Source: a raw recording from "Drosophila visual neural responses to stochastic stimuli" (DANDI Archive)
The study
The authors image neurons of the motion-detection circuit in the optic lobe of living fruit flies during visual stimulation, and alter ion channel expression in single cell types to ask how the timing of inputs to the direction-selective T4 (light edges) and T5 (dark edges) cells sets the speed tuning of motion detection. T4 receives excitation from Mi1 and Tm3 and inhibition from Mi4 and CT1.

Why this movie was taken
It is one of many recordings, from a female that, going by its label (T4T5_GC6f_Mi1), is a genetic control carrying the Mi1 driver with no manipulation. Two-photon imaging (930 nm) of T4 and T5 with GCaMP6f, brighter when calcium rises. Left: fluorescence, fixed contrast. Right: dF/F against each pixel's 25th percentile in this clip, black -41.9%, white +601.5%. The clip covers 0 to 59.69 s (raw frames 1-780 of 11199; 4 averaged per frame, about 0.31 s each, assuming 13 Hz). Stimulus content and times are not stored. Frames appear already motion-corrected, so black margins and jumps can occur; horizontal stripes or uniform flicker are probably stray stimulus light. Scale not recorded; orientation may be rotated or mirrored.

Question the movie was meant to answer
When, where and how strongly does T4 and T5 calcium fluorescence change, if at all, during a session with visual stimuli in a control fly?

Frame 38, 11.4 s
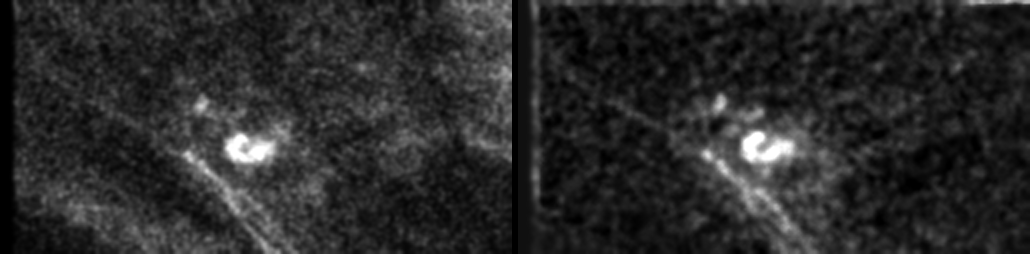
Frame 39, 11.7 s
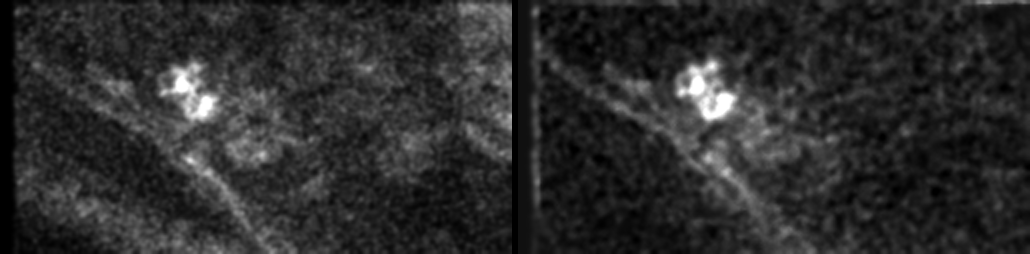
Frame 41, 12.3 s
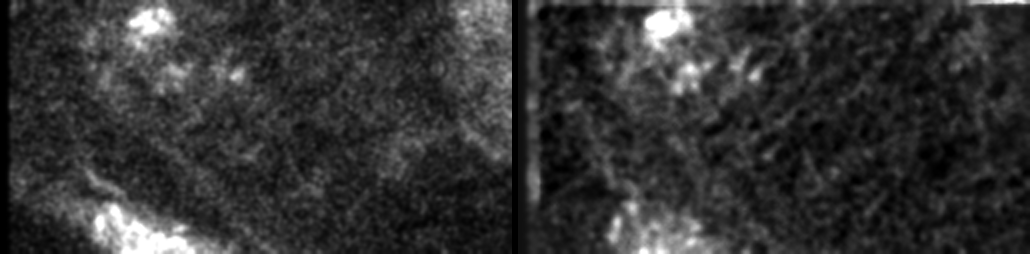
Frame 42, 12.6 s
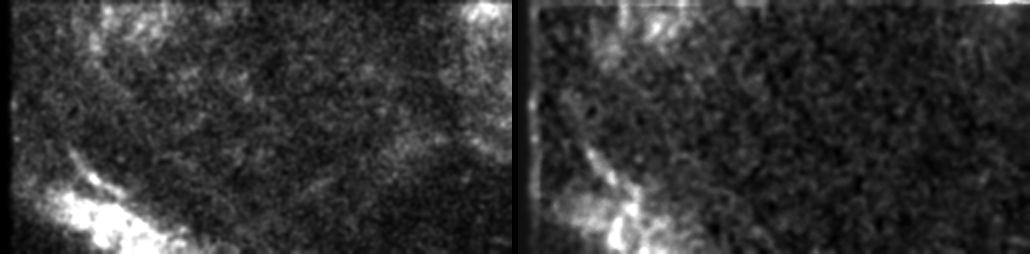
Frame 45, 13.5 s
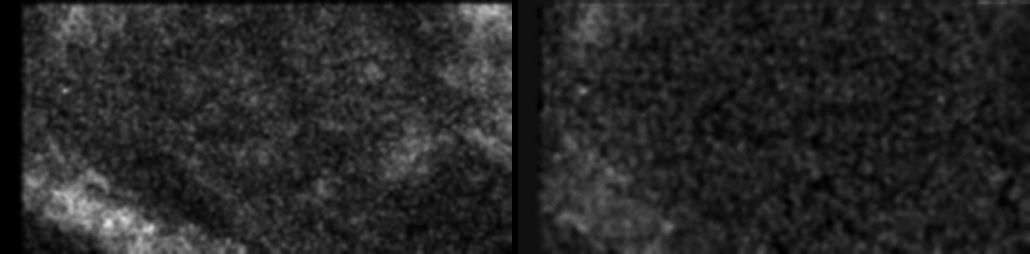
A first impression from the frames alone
Arbor sweeps reverse direction and move to a parallel track about one arbor's width away. Seen: in the first burst (10.8-12.6 s) arbors light and fade in turn toward the field border, and the second (22.8-24.6 s) takes nearly the same track. The third (33.5-35.4 s) starts with the border cluster, passes to a ring of boutons, then an irregular cluster, then a short bright process deeper in the neuropil, on a track slightly farther from the oblique axon tract. The fourth (45.5-47.7 s) repeats this reversed order. Established: T4/T5 terminals with opposite preferred directions lie in adjacent lobula plate layers. Inference: one plane catches two opponent layers, and opposite edges light each in its own retinotopic order. The step time of about 0.3 s per arbor would then measure edge speed across receptive fields.

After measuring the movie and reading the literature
Opposite sweeps light two neighbouring rows of terminals
In this fly, nerve terminals of motion-detecting cells light one after another along a row, and when the wave runs the other way a mostly different, neighbouring row lights instead, probably because a moving edge reversed direction and each row prefers one direction.

What cannot be tested comes first: stimulus direction and polarity are not stored, no marker identifies layers, and only the first minute was available. The cause is therefore inferred.

T4 and T5 cells report the direction in which light and dark edges move, and terminals with different preferred directions lie in different lobula plate layers. The first reader saw terminals light in sequence, then in reverse on a parallel track, and proposed two opponent layers in one plane.

The observation holds in this fly. In bursts 1 and 2 activity travels from deep in the neuropil to the field border; in bursts 3 and 4 it travels back. Peak time against position gives -0.93 and -0.86, then +0.86 and +0.80. Nine of ten quiet windows had no active block and the tenth had four. Response maps correlate about 0.55 within a direction and near zero or below across directions. Of 129 responsive blocks, 72 prefer one direction and 57 are mixed, so the separation is strong but incomplete. The rows sit 28-35 half-scale pixels apart, against frame shifts of at most 4. A fifth burst, cut off by the clip's end, returns to burst 1's terminals and order. Frame averaging and the baseline cannot produce a reversed order; axial focus was not measured.

Burst parity also switches the input path. Bursts 1 and 3 light the lower-left band and a straight tract; bursts 2 and 4 light mainly a curved tract. The band difference recurs in four of four other movies measured. Since T4 axons come from the medulla in bundles and T5 axons from the lobula in sheets, alternating light and dark edges is the simplest reading, untested.

In five other flies bursts 1 and 3 come at similar times, but bursts 2 and 4 are unclear by the same trace in some. Order reverses between bursts 1 and 3 in four of five, and between 2 and 4 in four of four testable, some on few blocks. The lateral offset recurs in three of five; in the other two it is opposite in sign and not significant. One fly, rec_15983080, does not reverse between bursts 1 and 3, and I cannot say why.

That 0.3 s per arbor measures edge speed is not supported: it is the frame interval.

None of this is new in kind. The nearest paper opened, PMC8769539, reports layered, retinotopic T4/T5 terminals and uses the time of each terminal's edge response to separate neighbours. The source paper could not be opened. What remains is a clear illustration of known organisation.

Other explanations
1. Movement, focus or processing creates the offset (about 2%). Offset 28-35 px, shifts at most 4 px, unchanged by registration. Averaging 4 raw frames blurs timing within 0.31 s but cannot reverse a sweep lasting 6-7 frames. The 25th-percentile baseline is the same for all bursts. Display clipping of the brightest arbors would shrink preferred peaks, so it would understate selectivity. Axial focus shifts were not measured.
2. Spontaneous wave (about 2%): B1 and B3 occur at similar times in all six flies, B5 returns to B1's terminals, quiet windows are empty.
3. The same terminals respond both ways and the offset is a threshold effect (about 3%): cross-direction map correlation is near zero and preferring blocks respond about 3 to 4 times more in their direction, though selecting blocks by preference inflates that ratio. The 57 mixed blocks keep this alive for part of the tissue.
4. One layer, with the two sweeps crossing different parts of the visual field (about 8%): would give an offset with the same tuning. Two separated rows at the same position along the sweep make it less likely; only the stimulus file could exclude it.

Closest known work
NEAREST: PMC8769539 (opened, passages read): GCaMP6f in T4/T5 terminals, ON and OFF edges in many directions; layers A and B average front-to-back and back-to-front; T4/T5 retinotopically organised; terminals clustered by direction index, contrast index and the TIMING of the preferred-direction response. Same: all the elements needed here. Differs: the passages read do not show a travelling sweep frame by frame. Left as new: only that illustration.
PMC13211874 (opened, passages read): edges at 20 deg/s in four directions; terminals clustered by x, y and response timing. Same principle, different question.
PMC5582866 (opened, passages read): subtypes project by preferred direction to layers 1-4; direction selectivity about 0.8 for gratings and for ON and OFF edges; lobula plate retinotopic.
PMC5047565 (opened, passages read): gratings in the four cardinal directions activate specific lobula plate sublayers; no sweep.
PMC6797552 (opened, passages read): T4 axons in medulla bundles, T5 in lobula sheets; anatomy only.
PMC12488493: seen in search only, not opened.

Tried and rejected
Local-peak ROIs gave 15 / 3 / 8 for the two preferences and mixed, too few in the second group because the mask and spacing dropped terminals near the border; replaced by 8-pixel blocks. Edge speed from step time: rejected, limited by frame interval and unknown scale. First registration failed on a function argument; an integer cross-correlation replaced it. Band centroid did not show a reversed sweep in B3, although the peak-time map does appear opposite in B1 and B3. B5 cannot test the band, because the clip ends before the band would light.

